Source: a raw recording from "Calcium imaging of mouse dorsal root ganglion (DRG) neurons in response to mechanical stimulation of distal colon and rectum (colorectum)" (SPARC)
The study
The authors image mouse dorsal root ganglia (DRG) ex vivo, still connected to the distal colon and rectum, to characterize how colorectal sensory neurons respond to chemical and mechanical stimuli and where they lie in thoracolumbar and lumbosacral DRG.

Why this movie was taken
It is one of many recordings across ganglia, mice and stimuli. This is the T13 DRG of a male mouse, 23.8 weeks, saline group. The stimulus, read from the file name, is probably graded colorectal distension (15 to 60 mmHg); onset times are not recorded. VGLUT2 sensory neurons express the calcium sensor GCaMP6f (brighter when calcium rises); only a small share of a ganglion's neurons serve the colon. Top panel: widefield fluorescence, reduced in size. Bottom: the same field, aligned, showing each spot's rise over its baseline relative to its surroundings (black none, white 7%), lightly smoothed in space and time. It hides field-wide changes; focus shifts, movement or debris can light it up, and rings or crescents during shifts are probably dust. 175 frames, 0 to 34.8 s, one in 12 of 2100 kept, so brief events can be missed. Scale not recorded.

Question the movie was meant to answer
Do any neurons in this ganglion change their calcium signal during the recording, and if so where and when?

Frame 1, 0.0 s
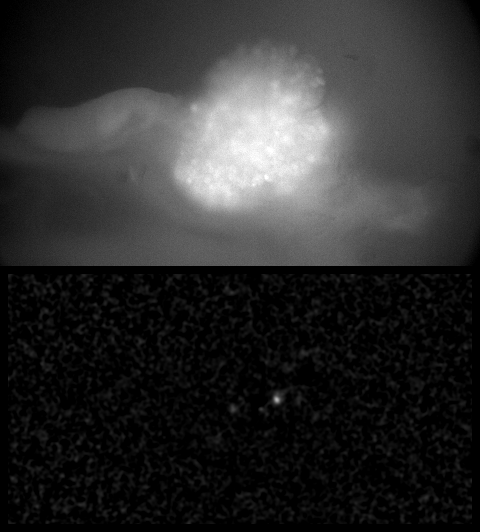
The dorsal root ganglion holds the cell bodies of sensory neurons whose single axon splits, one branch running out to peripheral tissue and the other into the spinal cord. Here the T13 ganglion is the bright, grainy mass of packed somata, and the paler strands leaving either side are probably its root and nerve. At T13 a minority of these neurons should supply the colon. When the gut wall stretches, mechanosensitive channels in their endings depolarize them. Spikes travel inward and, on invading the soma, open voltage-gated calcium channels, so GCaMP6f brightens within a fraction of a second and dims over a second or so as calcium is cleared. Graded distension, probably the stimulus here, would test which neurons fire and at what pressure.

Most neurons sit at their baseline calcium; their steady glow reflects GCaMP6f expression and resting calcium, not firing. One soma-sized spot near the middle of the ganglion is already clearly above baseline, with two much weaker spots on one side of it, a tiny one close by and a soma-sized one several cell widths away. The strong one is probably a neuron with raised calcium, either spontaneously active or already driven. Since stimulus onset is unknown and one frame has no time course, its cause stays open; a decline or repeated rises would support real activity over a focus artefact.

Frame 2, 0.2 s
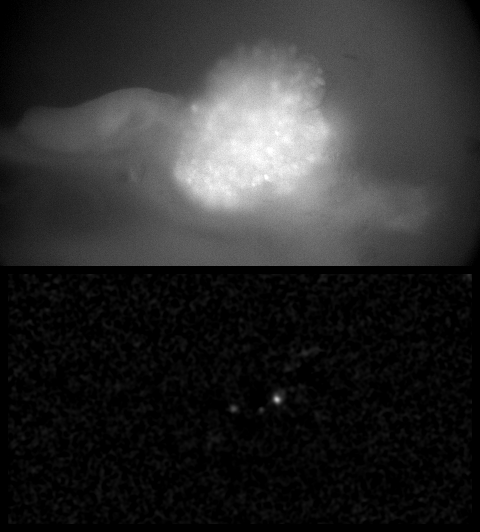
The central neuron is holding its calcium above baseline: its spot is about as strong 0.2 s later, in the same place, and the two fainter spots on one side of it also persist. That makes random camera noise an unlikely source, although the smoothing in time links such close frames. It says little yet about firing. In intact ganglia GCaMP6f separates single spikes only up to about 4 Hz and merges them by 8 Hz (PMC6513768), so a cell that had just stopped spiking and one still spiking would look much alike over this interval. A small focus offset at a bright cell would also look steady.

No other neuron clearly joins in. The faint elongated patch farther up the ganglion is barely above the background and is not shaped like a single soma, so I would not count it as a response. The rest of the ganglion shows no local calcium rise.

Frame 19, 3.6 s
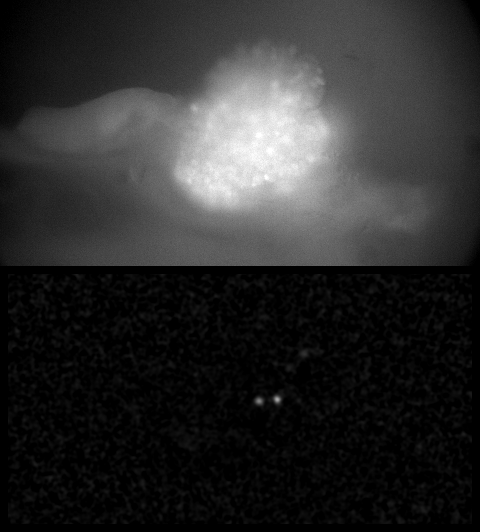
A second neuron has now raised its calcium. Its soma, beside the first active cell and just above the weaker small spot, was at baseline until about 1.4 s, showed faintly by 2.0 s and strengthened through 3.6 s, when it also stands out in the unprocessed view. A climb over more than a second suggests calcium summing across repeated spikes rather than one isolated spike, though smoothing blurs the onset.

The first neuron stays raised for over 3 s, dimming only slightly. After a single burst, its GCaMP6f signal should have fallen further, so it is probably still firing, although a steady focus offset remains possible. The faint outlying spot fades, returns weakly near 2.4 s and fades again, perhaps small transients in another neuron; the small spot below the new cell also disappears.

These differing time courses argue against one shared focus shift. Distension could be recruiting the second cell, but spontaneous firing is equally compatible without a known onset.

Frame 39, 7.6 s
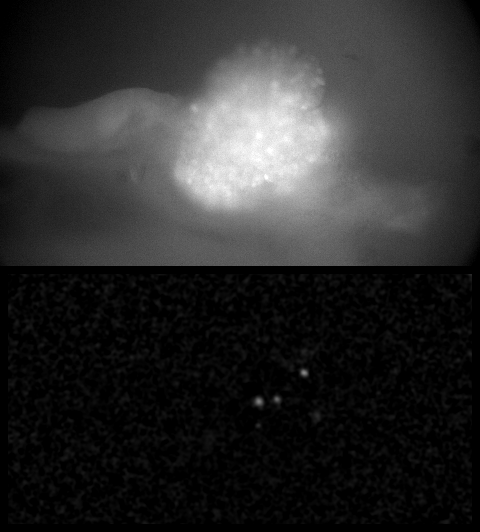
A third neuron has sharply raised its calcium. Its soma, farther up the ganglion and away from the first pair, was at baseline at 7.0 s and clearly above it by 7.6 s, still climbing. That rise is faster than the second cell's climb and suggests spikes arriving faster than calcium is cleared; whether it is a short burst or the start of a long train cannot be told yet.

The first neuron is now dimming gradually, while the second holds its level. Their split makes a common focus drift less likely. The first cell's decline over a few seconds is slower than plain clearance after a single burst, so its firing is probably slowing, perhaps through adaptation. A new small spot appears faintly a few cell widths below the second cell. It is not the tiny spot seen touching that cell earlier, and may be another weakly active neuron.

Staggered recruitment would suit neurons with different pressure thresholds, but independent spontaneous firing fits equally well. The faint, diffuse patches, including one toward the ganglion's flank since about 4.5 s, lack a soma's outline and could be out-of-focus cells or slight movement.

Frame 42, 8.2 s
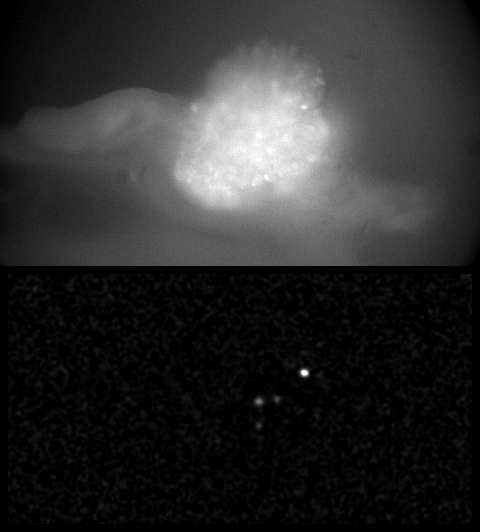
The third neuron is still loading calcium. Its signal climbs steeply from 7.6 to 8.0 s and reaches the top of the display range (7%), so any further rise or plateau by 8.2 s would be hidden. The soma now also stands out near the ganglion's edge in the unprocessed view, which supports a real GCaMP6f increase. A rise lasting about a second suggests a train of spikes adding calcium faster than pumps and mitochondria remove it, although temporal smoothing stretches the rise somewhat.

Meanwhile the first neuron keeps dimming and the second holds its level, while the small spot below it strengthens a little, so it may be a fourth, weakly active cell. The diffuse patch toward the flank fades without ever resolving into a soma. Opposite changes in nearby cells argue against a shared focus shift. The third neuron could be a higher-threshold distension afferent, but spontaneous firing remains possible.

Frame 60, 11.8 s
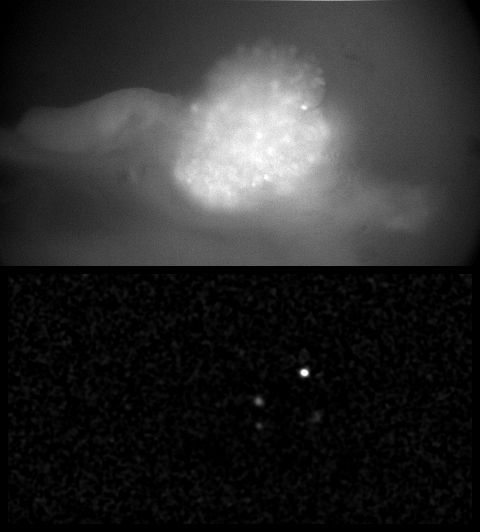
The third neuron is holding high calcium for more than 3 s after its steep rise: its soma stays at the top of the display range throughout, and in the unprocessed view it climbs until about 9.4 s and then holds within about a tenth of that level. A single burst should have partly cleared by now, so it is probably still firing, with no sign of a slow decline hidden by the display ceiling.

The first neuron has meanwhile returned to baseline, faint by 10 s and gone by about 11 s. This completed decline favours real calcium clearance after firing slowed or stopped over a fixed focus offset. The second neuron weakens only a little. The small spot below it strengthens until about 10 s, then dims by 11.8 s, which supports a weakly active fourth neuron.

The diffuse patch toward the ganglion's flank, which faded near 8 s, returns by 10.6 s, peaks around 11.2 s and spreads faintly. Its reappearance in the same place suits a deeper, out-of-focus neuron, but its irregular outline also fits slight tissue movement. One cell falling silent while another stays active could reflect different adaptation to distension or independent spontaneous firing.

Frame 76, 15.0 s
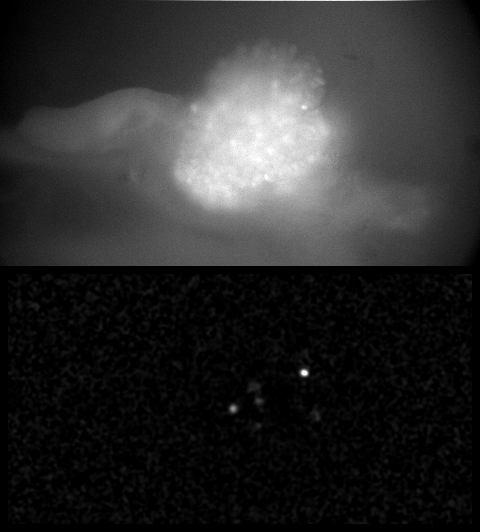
Another soma on the second neuron's far side from the third has begun firing, probably in a short train of spikes. Its calcium is barely raised at 12.4 s, climbs until about 13.4 s, then holds near that level through 15.0 s. A plateau of more than a second suggests continued spiking whose calcium entry roughly balances clearance. It is well separated from the first neuron, which stays silent, and matches the weak outlying spot that faded and briefly returned in the first seconds, so it is probably a fifth, intermittently active cell.

The second neuron meanwhile loses much of its signal and no longer stands out in the unprocessed view, so its firing has probably slowed. The small spot below it fades after 13.4 s. The third neuron stays near the display ceiling, now for about 7 s, consistent with sustained firing.

A weak, broad patch above the second cell appears near 13 s and waxes and wanes, and the flank patch persists; neither has a soma's outline, so they may be deeper cells or slight movement. This turnover of active cells does not distinguish distension from spontaneous firing.

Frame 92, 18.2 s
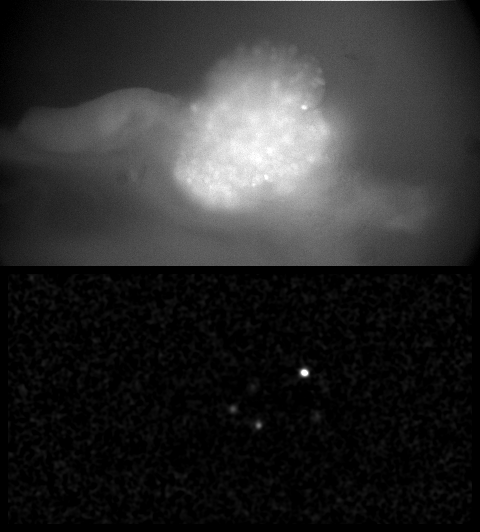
The third neuron is firing unevenly rather than steadily. Its calcium drops around 15.6 to 16.0 s, by about a third of its rise in the unprocessed view, where the display ceiling does not hide it, then climbs again by 16.6 s and holds through 18.2 s. This partial clearance followed by reloading suggests that its spike rate slackened and then picked up, so the long episode is better read as at least two runs of firing than as one constant train.

The second neuron fades from the rise display by about 17 s, though the unprocessed view shows it only part way down, so it is probably still firing sparsely or clearing slowly. The soma on its far side declines slowly over the whole interval, too slowly for clearance alone, so its firing is probably tapering off. The small cell below the second neuron strengthens from barely visible to a clear, compact spot, its strongest case yet for being a fourth, intermittently active neuron.

The broad patch above the second cell becomes rounder and peaks near 16.0 s, shows a weaker peak near 17.2 s, then nearly disappears, which fits a deeper, out-of-focus neuron with brief calcium transients, though slight movement remains possible. These opposing changes suggest cell-by-cell activity, with no visible common trigger.

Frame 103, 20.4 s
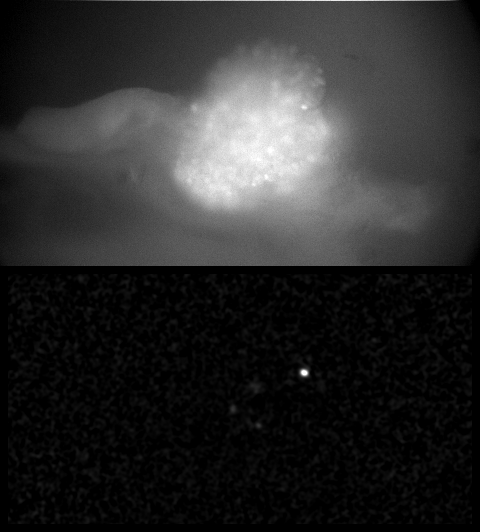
The deeper neuron suspected under the broad patch above the second cell has probably fired another short burst. Its signal rises from barely visible at 18.2 s to a rounded peak near 19.2 s, then nearly fades by 20.4 s. A rise followed by a decline of about a second fits calcium entry during a few spikes and then clearance. It follows the peaks near 16.0 and 17.2 s by two to three seconds, and this repetition in the same place favours an intermittently bursting cell, though a recurring tissue movement remains possible because its edges are still blurred.

The small fourth neuron dims steadily over 2 s, slowly enough that its firing is probably tapering rather than stopping abruptly. The soma on the second neuron's far side flickers weakly and ends somewhat lower. The flank patch brightens once more, peaking near 19.0 s, and has faded by 20.4 s. The third neuron stays clipped, now nearly 4 s after its last dip, and holds level in the unprocessed view until about 20 s, so it is probably still firing.

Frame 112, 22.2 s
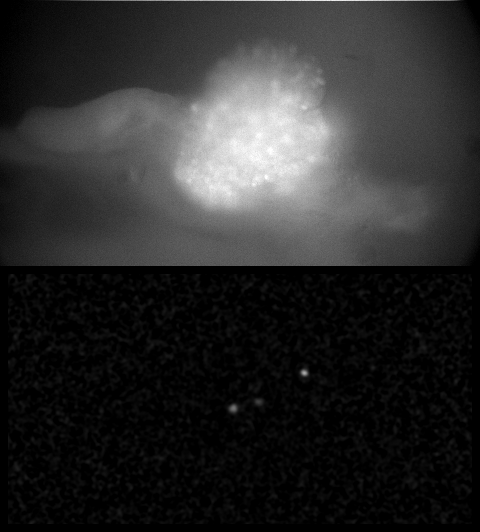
The third neuron is finally shedding calcium, so its firing has slowed. Its soma stays clipped through about 21.0 s, although the unprocessed view shows the decline starting near 20.2 s. The fall pauses between about 21.4 and 22.0 s before resuming, and the soma stands out less by 22.2 s. Clearance alone would have carried it steadily down, so a few spikes probably still arrived during that pause, and the dip near 16 s shows that it can reload.

The soma on the second neuron's far side does the opposite, climbing from about 20.4 to 21.4 s and then rising only slowly, which fits a renewed spike train. A faint, compact spot also appears by 22.0 s at the second neuron's site, so that cell is probably firing again.

The suspected deep neuron brightens again, near 21.2 s, and fades within a second, strengthening the case for repeated bursts, though slight movement remains possible. The small fourth neuron is back at baseline. Activity is still passing between individual cells, whether distension-driven or spontaneous.

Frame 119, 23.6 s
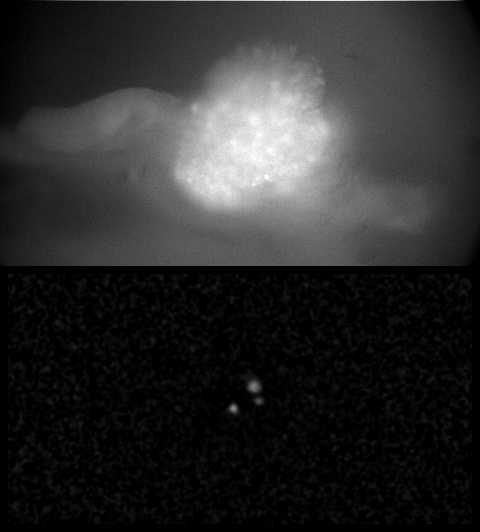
The third neuron has almost stopped firing and is clearing its calcium. Its signal falls smoothly from its 22.2 s level to barely visible at 23.2 s and to the baseline of the rise display by 23.6 s, and its soma no longer stands out by eye in the unprocessed view. A decline this quick, with no reloading, fits pumps and mitochondria removing calcium after a long spike train ends. About a fifth of its total rise remains, however, measured against the level before the train, so clearance is incomplete or a few spikes continue.

As it quietens, a cell just above the second neuron's site loads calcium. A faint, elongated patch at 22.8 s becomes a rounded spot by 23.2 s and is still strengthening at 23.6 s. This is probably the suspected deep neuron in a stronger burst, though a neighbouring soma could be responsible. Its outline, about half as wide again as the other active cells, suits an out-of-focus cell; slight movement now looks less likely.

The second neuron's site strengthens modestly, then levels off, while the soma on its far side still gains slightly, consistent with continued spiking. The handover need not be causal, and distension and spontaneous firing remain indistinguishable.

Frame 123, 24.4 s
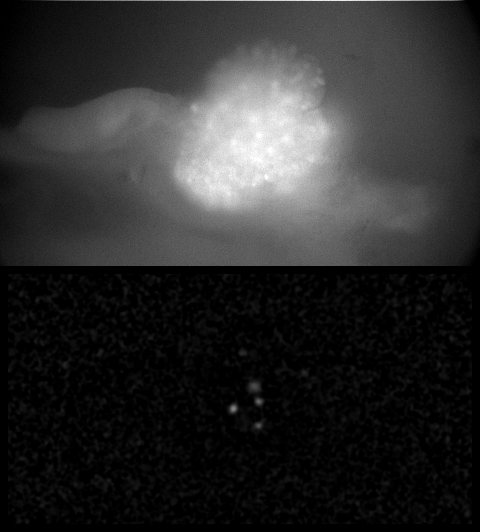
The probable deep neuron above the second cell is easing off its burst and clearing calcium. Its broad spot stays strong until about 23.8 s, then falls to little more than half by 24.4 s, a decay over a fraction of a second that fits pumps and mitochondria removing calcium once spiking slows. This is its strongest transient so far, and its rise and fall in one place support repeated bursting over slight movement.

The small cell below the second neuron, the fourth neuron again, is at baseline at 23.6 s, appears by 24.0 s and strengthens through 24.4 s, so it has likely resumed firing. The second neuron's site also brightens modestly, while the soma on its far side holds nearly level, consistent with continued spiking.

Two very faint spots emerge by 24.4 s. The one nearer the flank lies on the third neuron's own soma and rises from nothing within about 0.4 s, so that cell has probably fired a few more spikes within a second of clearing. The other, farther up the ganglion, is compact but too weak to call a response. Neighbours loading as one cell clears argues against a shared focus shift.

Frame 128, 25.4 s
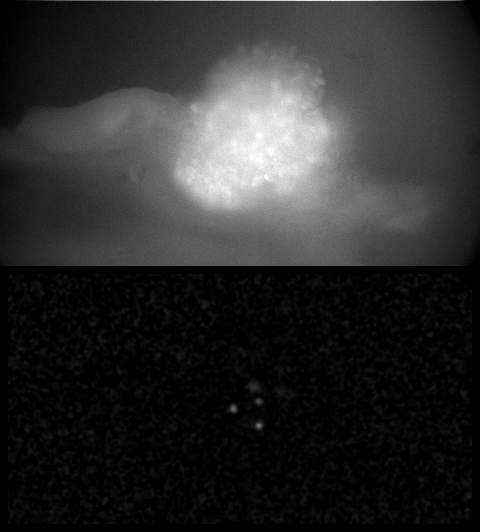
The probable deep neuron did not clear its calcium in one sweep. Its broad spot holds near its 24.4 s level until about 24.8 s, then fades to a weak remnant by 25.4 s. A few late spikes probably slowed the clearance.

The small fourth neuron keeps loading calcium, strengthening modestly into a compact, round spot that is now among the strongest in the ganglion. A rise continuing for over a second from its onset near 24.0 s suggests a spike train rather than a single spike. The second neuron's site and the soma on its far side each weaken a little towards the end, so their firing may be easing.

The third neuron's weak transient peaks near 24.6 s and is gone by 25.0 s, as brief as a few spikes would be. The faint spot farther up the ganglion peaks at about the same time and fades by 25.4 s; it is compact and stays in one place, so it may be another weakly active neuron. Activity is still strongest in the small central cluster, which does not reveal whether distension drives it.

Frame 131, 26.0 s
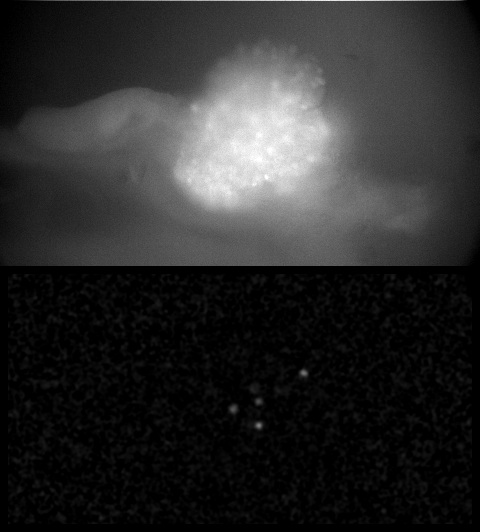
The third neuron, toward the ganglion's upper flank, has begun a new spike train. Its soma is at baseline at 25.4 s, barely visible by 25.6 s, and strengthens at each step to 26.0 s, when it rivals the strongest central cell. The rise comes about a second after its weak transient near 24.6 s, so its quiet since 23.4 s was a pause between bursts rather than lasting adaptation. The climb over about 0.4 s suggests several spikes adding calcium, with smoothing stretching the onset.

The small fourth neuron holds its level, so calcium entry probably still balances clearance there. The soma on the second neuron's far side dims modestly, the second neuron's site changes little, and the probable deep neuron's remnant keeps fading. Only one compact soma rises, which argues against a shared focus shift. Renewed firing could follow a distension step or a spontaneous rhythm.

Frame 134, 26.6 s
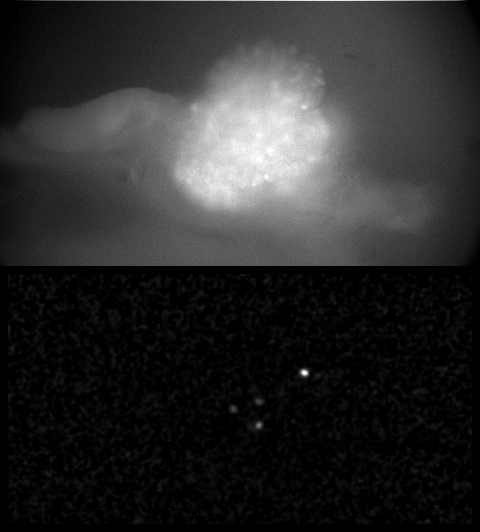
The third neuron is in a full second spike train. Its calcium climbs at each step to the top of the display range by about 26.4 to 26.6 s, and its soma again stands out near the ganglion's edge in the unprocessed view, where it has regained roughly three quarters of the height of its first train. Calcium is probably entering with each spike faster than pumps and mitochondria remove it. A cell that can reload this strongly about 3 s after clearing was not left refractory or depleted by its long first train.

The probable deep neuron fades to baseline, completing its clearance. The fourth neuron stays raised with little change, while the soma on the second neuron's far side and the second neuron's site weaken a little, consistent with slowing firing. Nothing here shows whether a new distension step restarted the third neuron.

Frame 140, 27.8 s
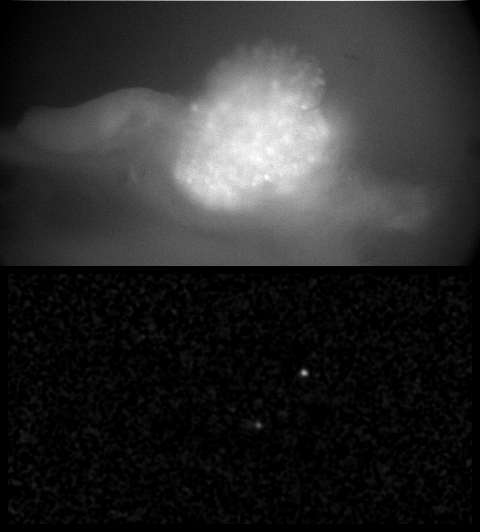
The third neuron's second spike train is already winding down, far shorter than its first. Its soma stays at the display ceiling until about 27.2 s, then falls to roughly two thirds of the range by 27.8 s, much as it began to clear near 22 s. Pumps and mitochondria are probably now removing calcium faster than spikes bring it in. It spent roughly one second at the ceiling, against about 13 s before, and in the unprocessed view it peaked near 26.8 s at about three quarters of the first train's height, so fewer spikes probably arrived, from adaptation or a weaker drive.

The central cells are quieting too. The soma on the second neuron's far side and the second neuron's site fade to faint remnants by about 27.6 s. In the unprocessed view the second neuron is only part way down and still falling, so its clearance is unfinished. The fourth neuron dims after about 27.4 s and stays visible. For once no cell is loading as others clear, so a shared cause such as falling gut pressure is harder to exclude. Focus drift is unlikely, because the quiet somata stay as sharp as before. The staggered timing still fits independent firing ending cell by cell.

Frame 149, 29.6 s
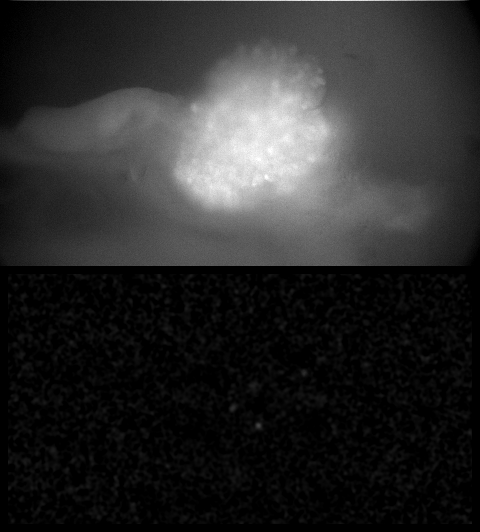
The third neuron keeps firing at a reduced rate for about a second, then its calcium clears further. Its signal drops by 28.0 s, but then holds at roughly half the display range with a slight recovery until about 29.0 s. Clearance alone would have carried it steadily down, so spikes were probably still bringing in enough calcium to balance the pumps. It then falls from 29.2 s to barely visible by 29.6 s, and its soma no longer stands out by eye in the unprocessed view. The second train therefore tapers over about two seconds rather than stopping abruptly.

The small fourth neuron stays weakly raised and loses only a little, probably through sparse continued firing. The soma on the second neuron's far side brightens again from about 29.0 s to a weak, compact spot at 29.6 s, and a faint broad patch appears at the suspected deep neuron's site at the same time. Both rises are small but clear of the background and sit on cells already seen to be active, so each is probably a few spikes. Changes in both directions argue against a shared focus drift.

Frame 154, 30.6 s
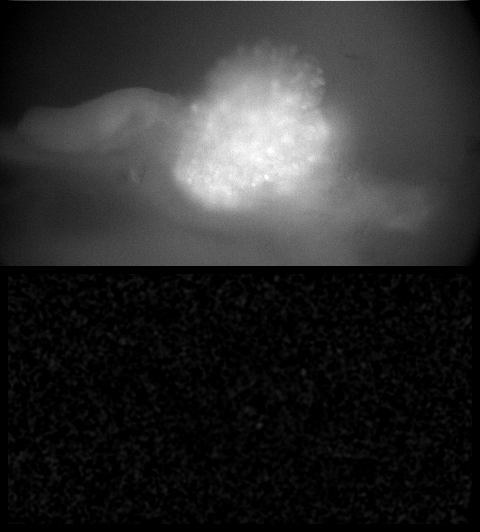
The ganglion has gone nearly quiet, with its last clearly active cell losing most of its calcium. The small fourth neuron dims from a compact spot at 29.6 s to a faint remnant by about 30.2 s and stays there, so the sparse firing that held it up has probably slowed or stopped, leaving pumps and mitochondria to clear the rest. The second neuron, already gone from the rise display, is also still losing calcium in the unprocessed view.

The third neuron fades to a trace by about 30.0 s, then shows a weak, compact spot at 30.2 to 30.4 s that is fading again by 30.6 s. It sits on the same soma and stands above the background flicker, so it is probably one or a few spikes, nothing like the earlier trains. The small rises at the suspected deep neuron and at the far-side soma fade by about 30.2 s, so each lasted about a second.

No lasting rise replaces these declines, so falling gut pressure could contribute, as could independent pauses. The third neuron has already restarted after one such silence, so this quiet need not be final.

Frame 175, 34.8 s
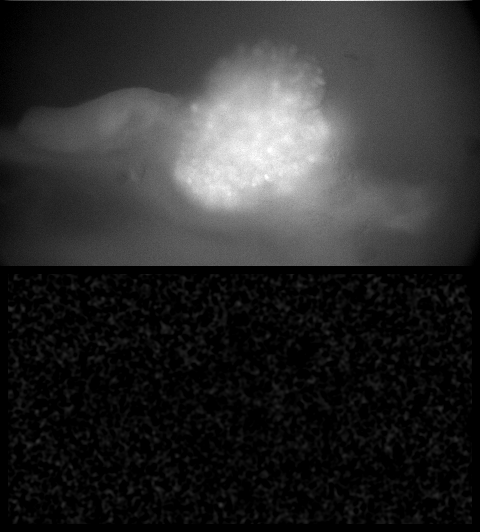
The third neuron fires once more, in a short, weaker burst, and as it clears the second neuron begins to load calcium again. The third cell's compact spot, barely visible at 30.6 s, peaks near 31.4 s, falls to about 40% of that by 32.0 s and is gone by 32.6 s. That brief rise and clearance fit a few spikes rather than a long train. In the unprocessed view this burst reaches about half the first train's height, after three quarters for the second. Three progressively shorter and lower episodes suggest adaptation or a waning drive, perhaps falling gut pressure.

The second neuron reaches its low point near 31 s and then climbs, in two steps, to the end, regaining roughly half of what it had lost. The rise display almost hides this, because its baseline for a cell active so long sits high, but the unprocessed soma brightens far more than quiet neighbours do. The fourth neuron's remnant disappears by 31.8 s, and a faint spot returns at its site from 33.4 to 34.2 s, perhaps a few spikes. The ganglion is therefore quiet in its strongest cell but not silent; the coarser grain in the last frame is field-wide noise. Overall, at least five neurons, plus a probable deeper one, changed calcium at different times. Without distension timing, evoked and spontaneous firing remain indistinguishable.

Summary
Sensory neurons of the T13 ganglion send spikes from peripheral endings toward the spinal cord. Spikes that invade the soma open calcium channels, and pumps and mitochondria then clear the calcium, so GCaMP6f tracks recent firing. Most neurons stayed at baseline while a few fired at separate times. The first was raised from 0 s and cleared by about 11 s. The second rose from about 1.2 s, faded slowly to about 20 s, returned from about 21 to 28 s, reached a low near 31 s and was rising again at the end. The third had three main episodes, about 7 to 23.4 s, 25.6 to 29.8 s and 30.8 to 32.4 s, with a weak transient near 24.6 s; its first was interrupted by a partial dip near 16 s. The fourth waxed and waned from about 7 to 31.6 s, with a faint return near 33.8 s. The far-side soma, weakly raised in the first seconds, was active from about 12.2 to 28 s and briefly near 29.6 s. A probable deeper cell burst near 13, 16, 17, 19, 21 and 23.6 s.

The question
Yes. At least five neurons changed their calcium, plus a probable deeper one. The third, near the ganglion's edge, is the clearest: it is clipped at 11.8 s, falling at 22.2 s, clipped again at 26.6 s and absent at 34.8 s, and its soma also brightens in the unprocessed view. The first, second, fourth and far-side cells lie centrally. Only the first cell's decline is clear here, but in a recording of the same ganglion and focal plane during mucosal shear a spot at its site rises and falls, which supports a neuron. Sharpness of quiet tissue barely changes, so focus drift explains little. The movie answers where and when well for the strongest cells. The rise display understates cells that are active for long, such as the second. It cannot show whether distension drove them, or that they serve the colon.

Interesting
1. The third neuron's episodes shortened from about 16 to 4 to under 2 s, and their heights fell to about three quarters and then half of the first. This could mean adaptation or falling drive. The weakening is well supported; the cause is a guess. Repeating a constant distension with synchronized pressure would separate them, with electrical nerve stimulation testing whether the soma still responds.

2. Several active cells lie close together in the middle of the ganglion, yet rise and fall separately. They could share a target tissue, or the grouping may be chance. Coupling through satellite glia is less likely: such dye coupling was absent in 3-month mice and found in 3-23% of neurons at 8-24 months (PMC9916822), and this mouse was about 5.5 months. I have low confidence in any link. Colonic retrograde tracing would test the target.

3. Some of this activity may not depend on distension. In the same-plane shear recording the sites of the first, second and deeper cells are active again, with similarly slow, staggered rises, while the third, fourth and far-side sites are quiet. Neurons answering both stimuli exist among colorectal afferents (PMC6513768), so shared sensitivity, gut contractions and spontaneous firing all remain possible; confidence is moderate that the sites recur, low about why. Unstimulated controls, pressure-locked repeats and block of the nerve toward the gut would separate peripheral drive from firing that starts in the ganglion.

